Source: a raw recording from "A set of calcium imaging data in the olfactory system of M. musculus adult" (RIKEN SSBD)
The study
In vivo two-photon GCaMP imaging of the adult mouse olfactory system, from sensory neurons in the nose to mitral/tufted (M/T) cells in the olfactory bulb. The collection was made to compare activity during nasal airflow (natural breathing, artificial sniffing or continuous flow) and during odors at several dilutions.

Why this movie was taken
It is one odor trial of many, in a living, tracheotomized mouse with GCaMP3 in M/T cells (dendrites in glomeruli, inferred). Odor: hexanoic acid 1:100 (inferred from the file name); artificial sniffing, one cycle per 0.6 s (inferred). Odor onset near 55 s is inferred, not recorded; offset is unknown. Both panels show the same 509 x 509 µm field. Left: fluorescence in gray. Right: dF/F against the mean of 48-53 s (black no change; red, yellow, white increases; blue, cyan decreases). 88 frames, 0.429 s apart, 3-frame running mean, cover 39.9-77.3 s of an 81 s recording. Sniffs are not resolved; fast flicker or banding may be aliasing. Motion and bleaching are uncorrected, and detector offset is not subtracted.

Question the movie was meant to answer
Does M/T calcium signal change around odor presentation, and if so where, when and in which direction?

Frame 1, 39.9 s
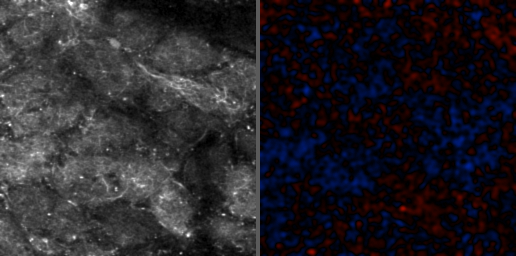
The mitral and tufted (M/T) cells of this olfactory bulb carry its output, and GCaMP3 in them reports calcium entering with their synaptic drive and firing. The rounded, finely textured territories are probably glomeruli filled with M/T dendritic tufts. Brighter fibres running between and into them look like dendrites, and one compact bright body beside a glomerulus may be a tufted cell soma. The darker gaps probably hold unlabelled juxtaglomerular cells and vessels.

From other work, each glomerulus gathers axons from sensory neurons expressing one odorant receptor. These axons release glutamate onto the tufts, while periglomerular and granule cells inhibit the M/T cells, so an odor can raise calcium in some glomeruli and lower it in others. Airflow alone can also drive the sensory neurons, partly through mechanical sensitivity, so the sniffed bulb is not silent before odor. The trial asks what hexanoic acid adds to that background.

About 15 s before the inferred onset, the M/T population sits near its later baseline. Resting fluorescence outlines the glomeruli, but dF/F shows only weak, mottled deviations of both signs, with faint broader patches that mostly fail to fill whole glomeruli. These could be ongoing activity, aliased sniff rhythm, slight tissue movement or noise; none indicates an odor response.

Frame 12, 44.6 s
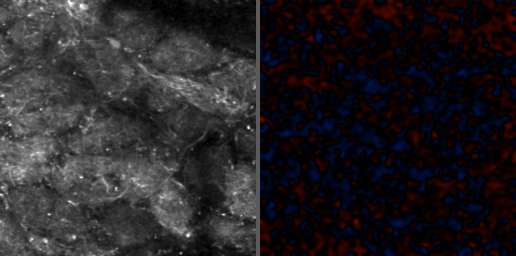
The M/T population holds its airflow-driven baseline through this interval, with no glomerulus entering a sustained high- or low-calcium state. The broad, weak decreases seen at 39.9 s have largely gone within about a second. Faint increases of about 5% then come and go: over the bright glomerulus low in the field near 41.2 and 42.5 s, and along the dendrite-rich bundle near 40.3, 42.0 and 43.8 s. All have faded by 44.6 s, and resting fluorescence in the tufts and fibres keeps the same pattern.

These patches return roughly every 1.5 s, the slow beat expected when a 0.6 s sniff is sampled every 0.43 s. They are therefore probably small bouts of sniff-locked input, and these two sites seem to feel the airflow more than their neighbours. In other work artificial sniffing or plain airflow drives sensory axons in about half of all glomeruli, to different degrees (PMC13116878). Any hexanoic acid response should be judged by whether it outlasts this flicker and fills whole glomeruli.

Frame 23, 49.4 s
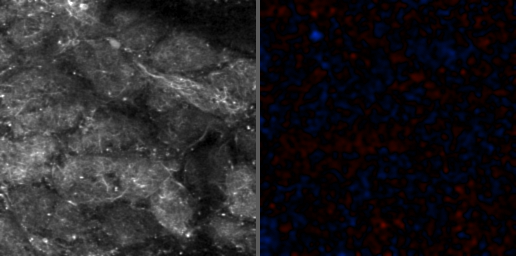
The M/T population is still idling on its airflow-driven background, and no glomerulus changes state. Calcium signal rises weakly across the lower half of the field at 45.5 s, gives way to weak decreases by 46.3 s that are widespread at 47.6 s, then rises again at 48.5 s, mainly over the elongated glomerulus low in the centre. That rise has faded by 49.4 s.

The 45.5 s increase crosses glomerular borders and the dark gaps, so it does not look like input through one receptor type. It could be shared sniff-locked drive to many glomeruli, seen as scan-wide bands because sampling aliases the rhythm; slight movement is also possible. A tiny spot beside the upper-left glomerulus is low at 49.4 s, as it was near 45 s, perhaps one process changing activity or focus.

The quiet at 49.4 s is partly built in, since it falls within the 48-53 s reference period. These swings set the noise floor for the odor.

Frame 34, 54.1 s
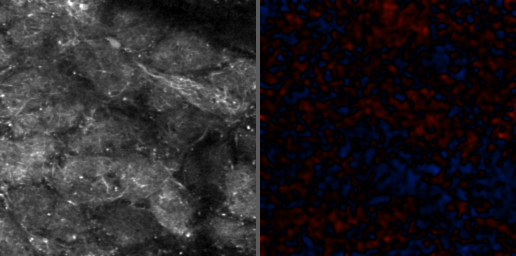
The M/T cells stay on their airflow-driven background up to about a second before the inferred odor onset, and no glomerulus takes on a sustained new calcium level. Calcium signal rises weakly low in the field at 50.2 s while dipping over the dendrite-rich bundle. By 51.1 s this has reversed, with the upper glomeruli slightly up and the lower ones slightly down. At 54.1 s weak rises and falls alternate in bands across the field, crossing glomerular borders and the dark gap at the top. This again fits aliased sniff-locked drive or slight movement better than input through one receptor type.

One dim lower-left glomerulus rises faintly around 52.4-53.2 s, perhaps a brief bout of local input, but it does not stay distinct. The tiny spot beside the upper-left glomerulus, low at 49.4 s, is high by 52.4 s, so it fluctuates in both directions, through either activity or focus. Resting fluorescence keeps its pattern.

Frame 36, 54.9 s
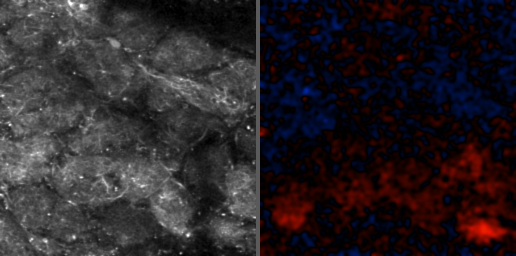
The M/T cells now begin what is probably their hexanoic acid response, with several glomeruli entering a higher calcium state together. At 54.5 s the field still shows only its usual flicker. By 54.9 s calcium has risen clearly in a small glomerulus at the lower right, in the dim territory above it and in the dim lower-left glomerulus, with a weaker rise across the elongated glomerulus between them. The lower-right pair also brightens in resting fluorescence.

Unlike the earlier bands, these rises have strong centres that match glomeruli, as expected if odor-activated sensory neurons release glutamate onto particular tufts. The weaker band joining them may be spread through neuropil, broader input or the sniff-locked background. If lines are scanned from the top, the lower glomeruli were sampled later and could seem to lead; the running mean also blurs onset.

Weak decreases near the dendrite bundle and in the left-hand glomeruli remain within earlier flicker, so inhibition is not yet established.

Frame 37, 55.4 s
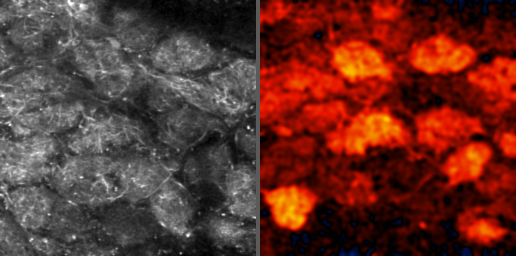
The M/T cells now respond across much of the field, with calcium climbing in a single frame interval (0.43 s) to fill whole glomeruli. The strongest rises, about 45-60%, are in the dim lower-left glomerulus, the central one, the upper-left one and the small lower-right one. The upper-right glomerulus and the two to the right of centre follow at about 30-45%, and the left-hand group more moderately. Sharp borders, and brightening of the tufts in raw fluorescence, argue against movement or the earlier banding. Sensory neurons of many receptor types are probably releasing glutamate together, as expected for a fairly concentrated odor.

The response is selective: the dendrite-rich bundle and the bright glomerulus low in the centre barely change, and the elongated one rises only weakly. Local inhibition or lack of matching receptors could explain this.

The left-hand decreases at 54.9 s have become increases, so they were not sustained inhibition. The upper glomeruli catching up so quickly favours scan timing over a true lead by the lower ones.

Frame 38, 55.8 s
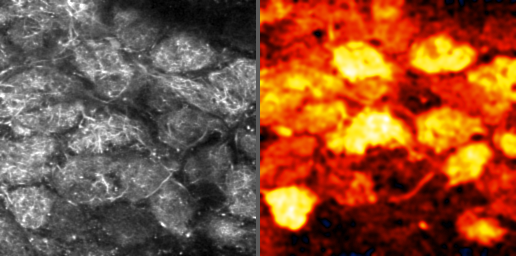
The M/T cells are still building the same response, with calcium rising further in the glomeruli already recruited at 55.4 s. The central, left upper and dim lower-left glomeruli are now strongest, and their tufts are brighter in raw fluorescence. The left-hand group and the pair right of centre follow, so receptor input still probably sets the ranking. The small lower-right glomerulus gains less. Because the running mean spreads a step over three frames, the true onset may be steeper than this climb.

The signal also follows cell shapes. The compact body beside a left-hand glomerulus, perhaps a tufted soma, has risen, as has a thin curved fibre below centre, probably a dendrite. This suggests that excitation reaches beyond the tufts, through spikes or spreading depolarization.

The dendrite-rich bundle, nearly unchanged before, now rises modestly, although out-of-focus light could contribute. The elongated glomerulus responds mainly at its left end, so it may be two glomeruli. The bright one low in the centre still barely responds, without clear suppression.

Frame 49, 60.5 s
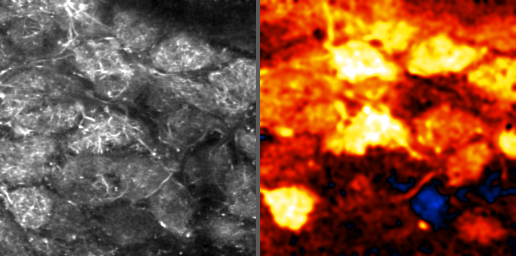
The M/T cells pass their peak and split into lasting and fading responses, while one glomerulus is now suppressed. The left-hand group, the pair right of centre and the small lower-right glomerulus peak first, near 56.2 s, and lose a third to a half of their calcium or more by 60.5 s. The two upper glomeruli, the central one, the lower-left one and a small one at the right edge crest by about 57.5 s and keep most of theirs. The dendrite-rich bundle also fades, from about 39% to 13%. The odor could still be present, so the sag may reflect receptor adaptation, presynaptic inhibition of sensory terminals or growing local inhibition.

The low-central glomerulus, after rising only about 10%, begins to drop below baseline by 56.7 s, fills with the decrease by 57.5 s and stays about 10% down. Its glomerulus-shaped border, beside a dendrite that remains elevated, argues against bleaching or drift. The lag behind excitation would fit periglomerular or granule-cell inhibition recruited by active neighbours. Loss of its own airflow-driven input is at least as likely: in other mice, M/T calcium suppression was nearly always matched by reduced glutamate onto the same tufts (PMC8059884). A spot inside it, initially spared, later joins the decrease.

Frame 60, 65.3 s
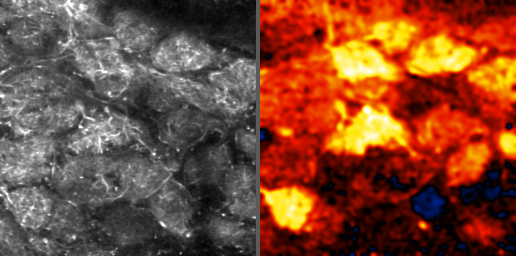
The M/T cells settle into a slowly declining plateau, roughly 10 s after response onset, while one late glomerulus joins. The upper, central, lower-left and right-edge glomeruli stay strongly elevated, each losing only about a tenth to a fifth of its calcium since 60.5 s. GCaMP3 typically decays within about a second, so this persistence implies continuing drive, either from odor still present or from activity outlasting it. No abrupt, shared fall marks odor offset.

The small glomerulus adjoining the lower-left one, almost silent until 60 s, climbs to about 22% by 62.7 s and holds there. Such delay suggests input that builds over many sniffs; slowly facilitating glutamate input has been seen with this odor in other mice (PMC8059884).

The left-hand group sags further and the small lower-right glomerulus fades, while the lower member of the pair right of centre holds or slightly recovers. Such uneven change fits glomerulus-specific adaptation and inhibition better than bleaching alone.

The low-central glomerulus stays suppressed, so its own input remains reduced or inhibition onto its tufts is sustained. A bright spot at its edge stays elevated, perhaps a process from a differently driven cell. The nearby curved dendrite fades gradually by 65.3 s, suggesting its excitation is waning.

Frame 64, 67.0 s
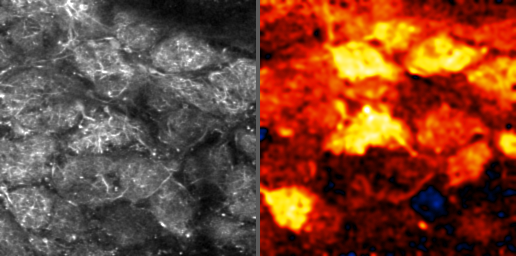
The M/T cells hold the same divided state, with no shared fall that would mark the odor leaving. The upper, central, lower-left and right-edge glomeruli keep high calcium with only a slight further decline, so their excitatory drive probably continues. The small lower-right glomerulus is fainter by 67.0 s, but its fade is hard to separate from frame-to-frame flicker.

The low-central glomerulus remains below baseline, though slightly less so by 67.0 s, which could be the start of release from suppression or just fluctuation. The territory to its right, which rose at onset, has lain slightly below baseline since about 60 s; it dips to about -6% at 66.6 s and is back near zero at 67.0 s. That is too shallow to count as a second suppressed glomerulus.

The curved dendrite holds at a little under half its peak contrast and stands out slightly more at 66.6-67.0 s. The upswing is small and comes with one in the dendrite-rich bundle, so it is probably a sniff-locked ripple rather than renewed excitation. Its calcium still differs from the suppressed tuft beside it, consistent with a cell driven through another glomerulus.

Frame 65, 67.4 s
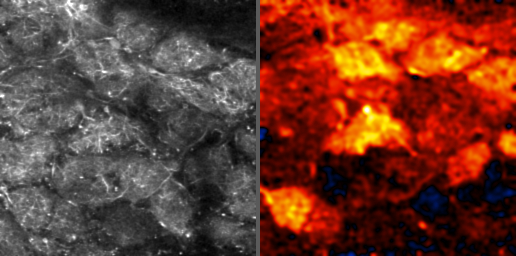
The M/T cells now lose calcium together, the first fall shared by nearly all the excited glomeruli, and probably the start of odor offset about 12 s after response onset. In one frame interval the upper, central, lower-left and right-edge glomeruli all drop clearly, as do the left-hand group and the upper member of the pair right of centre. Tufts also dim slightly in raw fluorescence. Less glutamate release from many sensory inputs at once would do this, and the running mean would soften an abrupt stop. A sniff-locked dip remains possible until the fall continues.

The decline is uneven: a bright spot on the central glomerulus stays high, the lower member of the right-hand pair loses less than its partner, and the late-recruited glomerulus adjoining the lower-left one does not fall at all.

The low-central glomerulus stays suppressed, though more patchily. The left end of the elongated glomerulus now dips just below baseline, perhaps through lingering inhibition or reduced input, although the dip is weak. The territory to the right of the low-central glomerulus was already slightly low and does not deepen.

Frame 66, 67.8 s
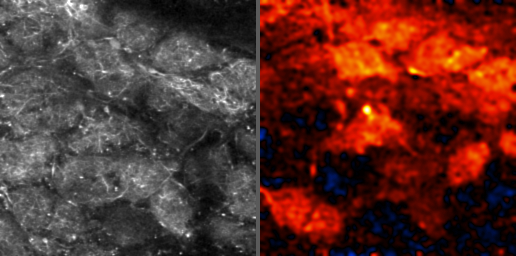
The M/T cells continue their shared loss of calcium, which makes odor offset more likely than a sniff-locked dip. The central and lower-left glomeruli fall furthest, and the upper ones and the left-hand group also decline, as expected if sensory terminals release less glutamate and GCaMP3 follows with its own decay. The lower member of the pair right of centre still loses little, so its drive or calcium clearance differs. The small glomerulus adjoining the lower-left one even edges up, from about 20% to 28% since 67.0 s.

The low-central glomerulus moves the opposite way, going from suppressed to about 10% above baseline in one frame interval. Bleaching would not do this, and a uniform drift is unlikely. Either its airflow-driven sensory input has returned as the odor cleared, or inhibition recruited by odor-driven neighbours has been lifted; calcium in the tuft alone cannot tell these apart.

The left end of the elongated glomerulus and parts of the left-hand group now dip weakly below baseline, perhaps through lingering inhibition or reduced input. The curved dendrite has largely faded, while the compact spot on the central glomerulus stays high, possibly a soma clearing calcium slowly.

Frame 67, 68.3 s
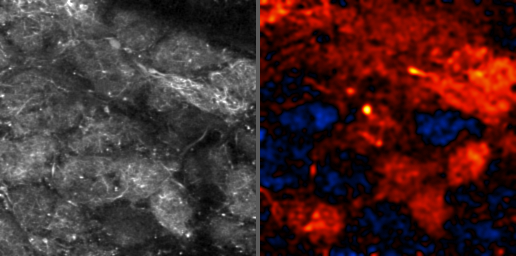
The M/T cells lose most of their odor-evoked calcium in this interval, confirming offset, while two glomeruli swing below baseline and others begin to rise. The upper-left glomerulus and most of the central one fall nearly to rest, and the small right-edge one fades sharply. Part of the left-hand group and the upper member of the pair right of centre become clearly suppressed within glomerulus-like borders. Indicator decay alone would stop at baseline, so lingering inhibition, intrinsic after-hyperpolarization or adapted sensory input is probably cutting airflow-driven activity. Bleaching would not be so local or sudden.

The low-central glomerulus, suppressed during odor, now rises to about 20% above baseline, a reversal that may be brief. The dendrite-rich bundle is also rising, from about 15% to 28% since 67.4 s, even as the tuft it adjoins is still losing odor-evoked calcium. This looks like new drive rather than slow clearance.

The lower right-hand member of the pair remains elevated, as does the late-recruited glomerulus adjoining the lower-left one, although the lower-left tuft itself has nearly emptied. The compact spot and a few thin processes outlast the central tuft, so particular cells may keep firing or clear calcium slowly.

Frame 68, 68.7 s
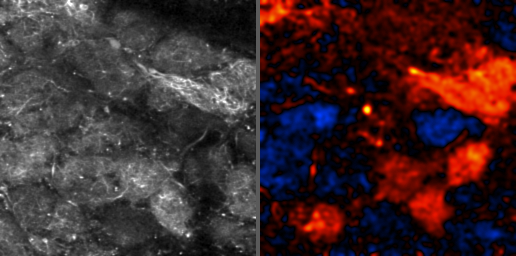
The M/T population now divides into opposite after-odor states rather than simply returning to rest. Residual calcium in the two upper glomeruli drains toward baseline, with patchy dips in the left one. Suppression meanwhile deepens and spreads through the left-hand group, and fills the upper member of the pair right of centre to a sharp border. These tufts were excited by odor, so recurrent inhibition outlasting their input, after-hyperpolarization or adapted sensory input could hold them below airflow-driven activity.

The low-central glomerulus, suppressed during odor, climbs further to about 26%, so its reversal is not a one-frame swing. The dendrite-rich bundle brightens quickly, by about 10% in one frame interval, as its upper surroundings fade. This is an off-response, perhaps through disinhibition or returning sensory input; a focus shift is unlikely, since the neighbouring tufts do not brighten with it.

The lower right-hand member stays high and edges up. The small glomerulus adjoining the lower-left one also keeps its calcium, while the lower-left tuft has almost cleared. The compact spot and thin processes on the central glomerulus persist while its tuft empties, so their calcium follows a slower course.

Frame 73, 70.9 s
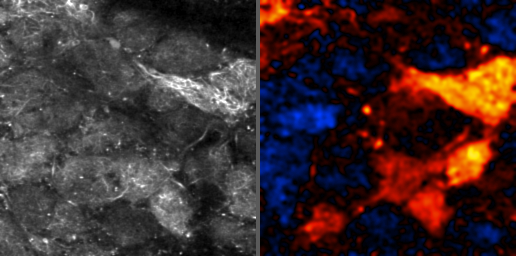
The M/T cells are now mounting a sustained off-response in a subset of glomeruli, with calcium still climbing more than 3 s after the odor probably ended. The dendrite-rich bundle and its adjoining tuft rise fastest by 69.1 s, then more slowly toward about 60%, and their fibres brighten in raw fluorescence. The lower member of the pair right of centre climbs alongside, from about 33% to 58%, and the right part of the elongated glomerulus rises more weakly. A fresh rise needs new drive, perhaps rebound from inhibition, disinhibition or delayed sensory input. The low-central glomerulus climbs too, to nearly 40% by 70.0 s, and then levels off.

Suppression is being redistributed. The upper member of the pair recovers to about baseline by 70.9 s, though scattered light from brighter neighbours may help, while the left-hand group stays low. The upper-right glomerulus, strongly odor-excited, now dips slightly below baseline, suggesting delayed inhibition or adapted input. The compact spot on the central glomerulus fades by about a third in 2 s, much slower than the tuft it sits on, consistent with slow clearance. The small glomerulus adjoining the lower-left one starts to decline, while the lower-left tuft itself is at baseline.

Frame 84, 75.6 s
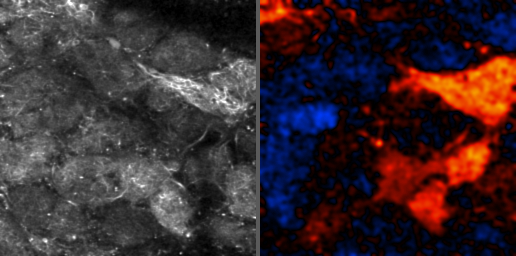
The M/T cells hold their off-response and only slowly wind it down, while what remains of the odor excitation clears. The dendrite-rich bundle with its tuft and the lower member of the right-hand pair pass their high point near 72-73 s and ease afterwards, yet all stay at about 40-55% at 75.6 s. That is about 8 s after probable offset, too long for GCaMP3 decay alone, so raised excitatory drive or reduced inhibition probably persists. The low-central glomerulus keeps its elevation, so it was not brief, though it too sags a little, from about 40% to 30%; the right part of the elongated one dims similarly.

The sag is not smooth. These off-responding glomeruli carry a small ripple of about 1.5 s, the beat expected from a 0.6 s sniff at this frame rate, whereas the suppressed left-hand group does not. Their continuing activity is therefore probably still paced by airflow.

The small glomerulus adjoining the lower-left one loses half its calcium by 72.6 s and only a faint trace remains at 75.6 s, a late tail of the odor response. The compact spot fades too, but a neighbouring spot and thin process persist.

The left-hand group stays suppressed. A weak decrease also spreads through the upper-left glomerulus, consistent with delayed inhibition or adapted input, though bleaching could contribute to so shallow a fall.

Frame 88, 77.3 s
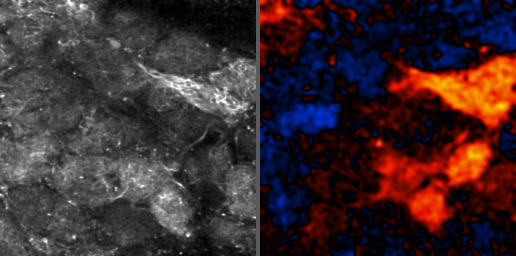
The M/T cells end the movie still divided, with the off-response persisting about 10 s after probable odor offset. Calcium in the dendrite-rich bundle and its tuft, the lower member of the right-hand pair, the low-central glomerulus and the right part of the elongated one dips around 76.0-76.8 s, then is higher in all of them by 77.3 s. The winding-down is therefore not steady. Much of the swing fits the sniff-locked ripple already carried by these glomeruli; the lower pair member, which recovers from about 35% to 49%, also drifts more slowly. Persistence at 25-60% suggests that these circuits receive more airflow-paced drive, or less inhibition, than before the odor.

The left-hand group keeps a sharply bounded suppressed core at about -16%, while the weaker decrease around it thins by 77.3 s. That could be early recovery or a brief fluctuation. The trial therefore shows excitation and suppression during odor, then partly reversed states that have not returned to baseline.

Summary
Sensory neurons carrying one receptor type converge on each glomerulus and excite its M/T tufts, while local interneurons inhibit them. GCaMP3 reports the resulting M/T calcium on top of sniff-driven background activity. From 39.9 to 54.5 s the population only flickered weakly, partly at the 1.5 s beat expected from aliased sniffs. Several glomeruli rose at 54.9 s, and by 55.4 s excitation filled glomeruli across much of the field. Peaks fell between 56.2 and 57.5 s. Afterwards the upper, central, lower-left and right-edge glomeruli held high calcium, while others sagged, the low-central one stayed about 10% below baseline until 67.4 s, and a small glomerulus adjoining the lower-left one joined only at 61-63 s.

A shared fall beginning at 67.4 s probably marks odor offset. Most excitation cleared within about 1.5 s, but the population did not simply return to rest. By 68.7 s the left-hand group and the upper member of the right-hand pair were suppressed, while the low-central glomerulus had reversed. It reached about 40%; the dendrite-rich bundle, its adjoining tuft and the lower pair member climbed to about 60% near 72 s. All remained high at 77.3 s, with the left-hand core still suppressed.

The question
Yes, M/T calcium changes in both directions. This trial answers where and in which direction clearly, but when only partly. Compared with 39.9 s, the frames at 54.9-55.8 s show glomerulus-shaped increases. At 65.3 s strong excitation coexists with low-central suppression, which began by 56.7 s. The 68.3 and 77.3 s frames show suppression and increases after the shared fall.

Odor onset is inferred and offset unrecorded, but two other hexanoic acid trials of the same field rise near 55 s and start a broad fall near 67 s, so both changes are probably locked to the stimulus. Those trials repeat the left-hand after-suppression, the low-central and bundle rises and the late glomerulus. They do not repeat the low-central suppression: that glomerulus was excited in one and near baseline in the other. None is an air or solvent control, so odor specificity, and receptor input versus local inhibition, remain unresolved. The left-hand core was bright again when the presumed next trial began, which argues against bleaching there.

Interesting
1. The low-central glomerulus reversed from suppression to elevation within about a second of the shared fall. It rose as much after odor in trials where it had not been suppressed, so release from suppression cannot be the whole cause. In other mice M/T suppression usually followed reduced glutamate input (PMC8059884), so recovery of its own sensory input is a strong alternative to lifted inhibition. Imaging sensory terminals and M/T cells together, with GABA receptors blocked locally, could separate these.

2. The bundle, its tuft and the lower pair member stayed high for about 10 s, although all had also been excited during odor. They, like the low-central glomerulus, carried the aliased sniff rhythm afterwards, while the suppressed group did not, so their activity is probably airflow-paced. Residual odor on sensitive receptors or lasting network excitability could amplify it. The bundle's off-response recurs across trials; the pair member's varies from none to strong. Dilution series, odor-concentration recording and airflow interruption would test it.

3. A compact spot about 12 µm across on the central glomerulus outlasted its tuft, taking about 2.5 s to halve after 68.7 s. It may be a soma or process of one cell with prolonged firing or slow calcium clearance. It recurs in the other trials, but its identity is uncertain; sparse labelling, z-stacks and targeted electrical recording would help.

